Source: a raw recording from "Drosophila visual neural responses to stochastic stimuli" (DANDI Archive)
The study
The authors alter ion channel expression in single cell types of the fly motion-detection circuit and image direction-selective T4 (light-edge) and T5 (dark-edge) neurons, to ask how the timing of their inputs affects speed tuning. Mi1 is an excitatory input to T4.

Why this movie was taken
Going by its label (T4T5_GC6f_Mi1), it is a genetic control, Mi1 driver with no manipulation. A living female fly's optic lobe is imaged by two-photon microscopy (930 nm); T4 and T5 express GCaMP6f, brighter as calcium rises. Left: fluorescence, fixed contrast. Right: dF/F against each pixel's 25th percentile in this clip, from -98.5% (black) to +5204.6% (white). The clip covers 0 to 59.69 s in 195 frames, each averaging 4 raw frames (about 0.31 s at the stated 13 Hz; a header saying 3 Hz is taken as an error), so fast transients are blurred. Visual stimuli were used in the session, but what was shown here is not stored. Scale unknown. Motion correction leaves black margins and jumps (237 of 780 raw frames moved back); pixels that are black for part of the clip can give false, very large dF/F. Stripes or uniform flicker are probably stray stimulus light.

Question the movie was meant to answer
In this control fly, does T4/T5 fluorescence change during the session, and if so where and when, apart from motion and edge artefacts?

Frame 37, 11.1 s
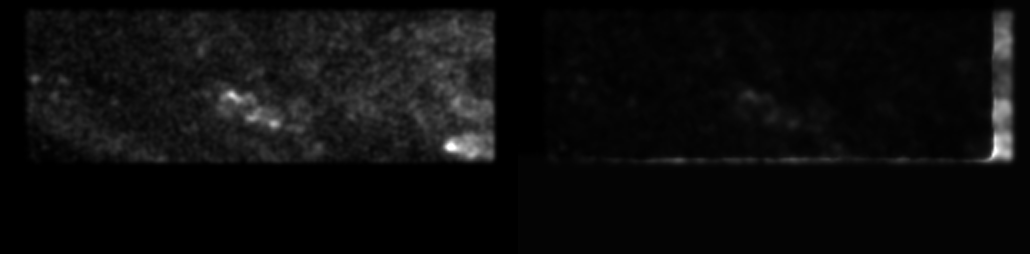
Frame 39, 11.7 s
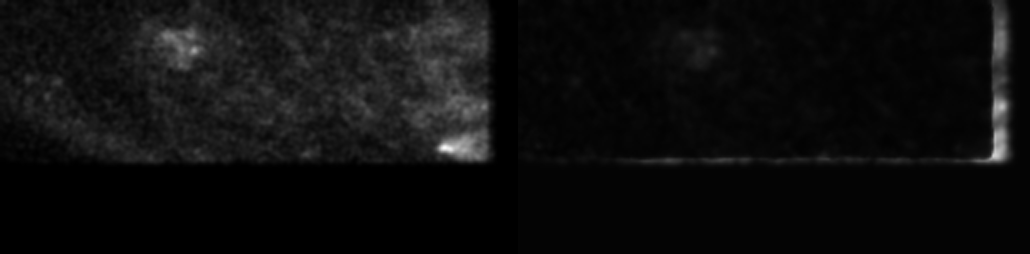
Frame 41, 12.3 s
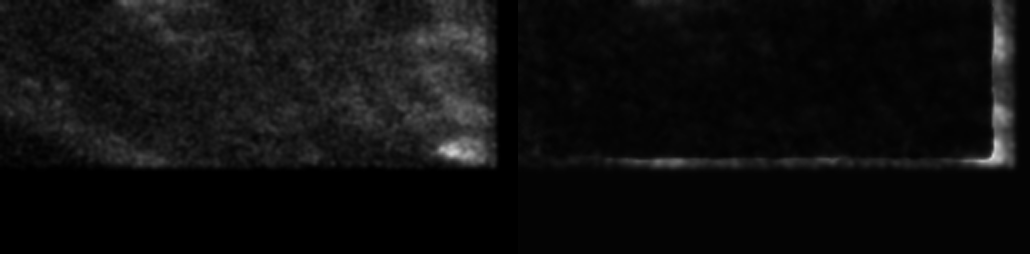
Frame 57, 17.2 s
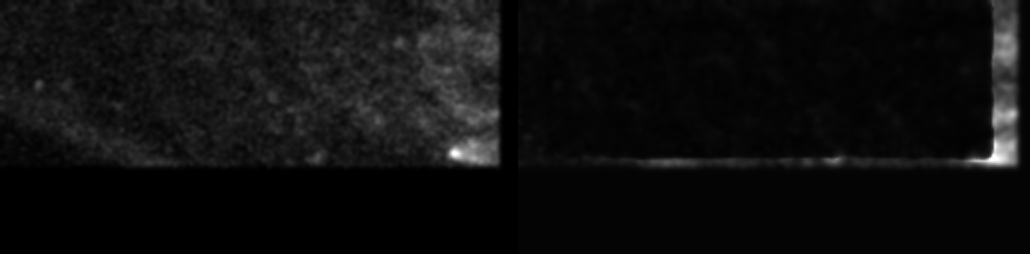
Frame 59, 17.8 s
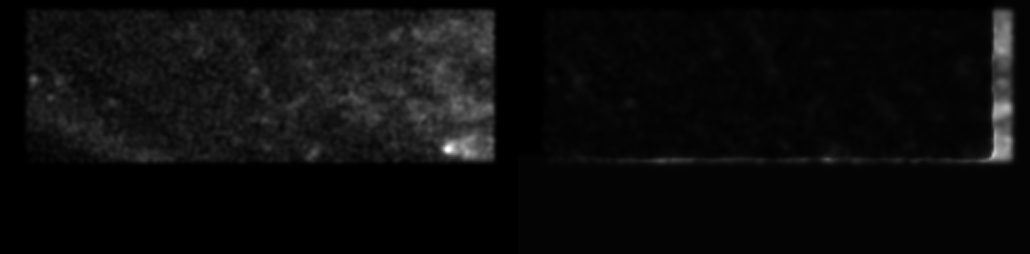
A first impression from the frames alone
Travelling activity reverses after two responses, and the fifth response returns to the first site: a possible 48 s direction-by-polarity cycle. Seen: activity runs from the mottled side toward the field edge at 10.8-12.3 s and broadly the same way at 22.8-24.0 s. It runs the opposite way at 34.8-35.4 and 46.2-47.7 s, and at 59.1 s the first row's site lights again, about 48 s after its first response. Sites strong in one pair are weak in the other. The background light rises around the first, third and fifth responses and falls around the second and fourth. Inference: the order may be light edge then dark edge one way, light then dark the other way, then repeat. T4 and T5 cells sharing a preferred direction share a lobula plate layer (established), so direction should select the sites and both polarities should share them. The exact prediction is that the next dark edge, near 71 s, should reuse the sites of the second response.

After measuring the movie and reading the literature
Fly motion neurons repeat sites after 48 seconds
In this control fly, motion-sensing cells light up every 12 seconds, at one set of places for the first, second and fifth events and another set for the third and fourth; 3 of 6 flies show this clearly, as expected if a screen showed bright and dark edges one way, then the other way, then began again.

Two decisive tests are missing. There is no stimulus record, and the clip stops before the edge predicted near 71 s. What follows covers five events in each of six flies.

T4 and T5 cells report moving light and dark edges, and their terminals are sorted in the lobula plate by preferred direction. Edges in opposite directions should therefore light different places, light and dark edges in one direction should share places, and activity should sweep as the edge crosses the eye.

The observation is there. After registration, which removes the field jump near 26.8 s, five events about 12 s apart stand 3 to 8 times above quiet windows. Events 1 and 2 sweep up and left. Event 4 sweeps back; event 3 does too, but over three frames. Sites match for 1-2, 3-4 and 1-5 (0.46, 0.53, 0.54), and the six cross pairs are near zero. Event 5 replays the start of event 1 at 48.3 s. Quiet windows give no matches, so neither averaging nor static brightness explains it.

Across flies the support is uneven. Background light alternates in 6 of 6. The split of events 1, 2, 5 from 3, 4 is the best of ten possible splits in 4 of 6 flies, and clear in 3 of 6: this fly, the Tm3 control and the slo control. Sweeps fully reverse in 2 of 6, this fly and the Tm3 control, where two strips serve edges 1, 2, 5 and two others serve 3, 4. Against this, other2, with the same genotype label, shows no split; slo sweeps do not reverse; other3 is weak and loses the 48 s replay; the CT1 control is spoiled by motion. The light ramp at edge 5 favours the 48 s match at fixed lag in 5 of 6 flies, but not in main or slo when the lag is free.

The plane shift fails as an explanation because event 5 comes after it and uses the first sites, and two steadier flies show the same split. Polarity alone fails in the main movie because edges of one polarity do not share sites there, though a faint band in other2 and other3 does answer mainly light edges.

I hold the five-edge order at 0.85 and the continuing cycle at about 0.75. Layer, cell type and screen direction are inferred. The source paper could not be opened. The nearest paper opened, PMC5582866, already shows direction-sorted layers with ON and OFF edges, and such edge probes are standard. Nothing biological is left as new.

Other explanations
1. Field or plane shift at 26.8 s changes the sites. For: timing fits in the main movie, and event sizes fall afterwards. Against: event 5, after the shift, returns to event 1 sites (0.54) not to 3-4 (0.00, -0.02); Tm3 and slo have the split with drift under 1.5 px SD. Likelihood 0.03.

2. Polarity alone selects sites. Against: in main, 1-3 is 0.01 and 2-4 is 0.00; the light/dark split ranks 3 to 8 of 10 in every fly. For: in other2 and other3 a faint band answers mainly light edges and, with it included, event 1 matches 3 better than 2. This is perhaps T4 dendrites; other2 remains unexplained outside the band. Likelihood 0.03 for the main movie.

3. Spontaneous travelling activity. Against: events near the same times in separate flies, following the light cycle. Likelihood <0.01.

4. Something other than opposite directions separates 1,2,5 from 3,4, such as a different axis or screen region. For: full sweep reversal in only 2 of 6 flies. Against: nearly exact reversal in Tm3, and light-ramp half-times shift the predicted way in four other flies and in main. Likelihood about 0.1.

5. Longer cycle that diverges after edge 5. Only one step of repetition is in the clip. About 0.1-0.15.

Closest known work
Nearest: PMC5582866 (Haag 2017; opened in passages). T4/T5 project by preferred direction into one of four lobula plate layers; preferred direction is very uniform within each layer, and ON and OFF edges give similar selectivity. Same: direction sets the site for both polarities. Differs: known stimulus, averaged maps.

PMC7069908 (review; opened in passages): T4 prefer ON edges and T5 OFF edges, in joint layers. Same explanation.

PMC13211874 (opened in passages): T4/T5 recordings always start with ON and OFF edges in four directions to choose regions. Similar probe, another laboratory; the passages do not give this 12 s order.

PMC5047565 (opened in passages): each direction activates its own lobula plate region; gratings, not edges.

Left as new: no biology; only a reading of the missing stimulus order from these files.

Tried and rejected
Latency gradients for events 3 and 5 in main: too brief. Stray-light derivative shape as a direction readout: too noisy alone. Free-lag ramp fit for edge 5: mixed, against in main and slo. Event 1 played backwards against event 3: only 0.17 (main) and 0.19 (Tm3), so sites differ rather than reverse. CT1 control: registration failed in places (minimum correlation -0.13).

Could processing make it? Averaging 4 frames blurs timing to 0.31 s and may distort speeds, especially in events 3 and 5, but cannot create matching sites 48 s apart. Moved frames and black margins could make edge signals; incomplete pixels and edge strips were left out in the main movie, and quiet windows gave no matches. Excerpting to 60 s cuts event 5 short and hides edges 6-8, so the cycle length rests on one return.

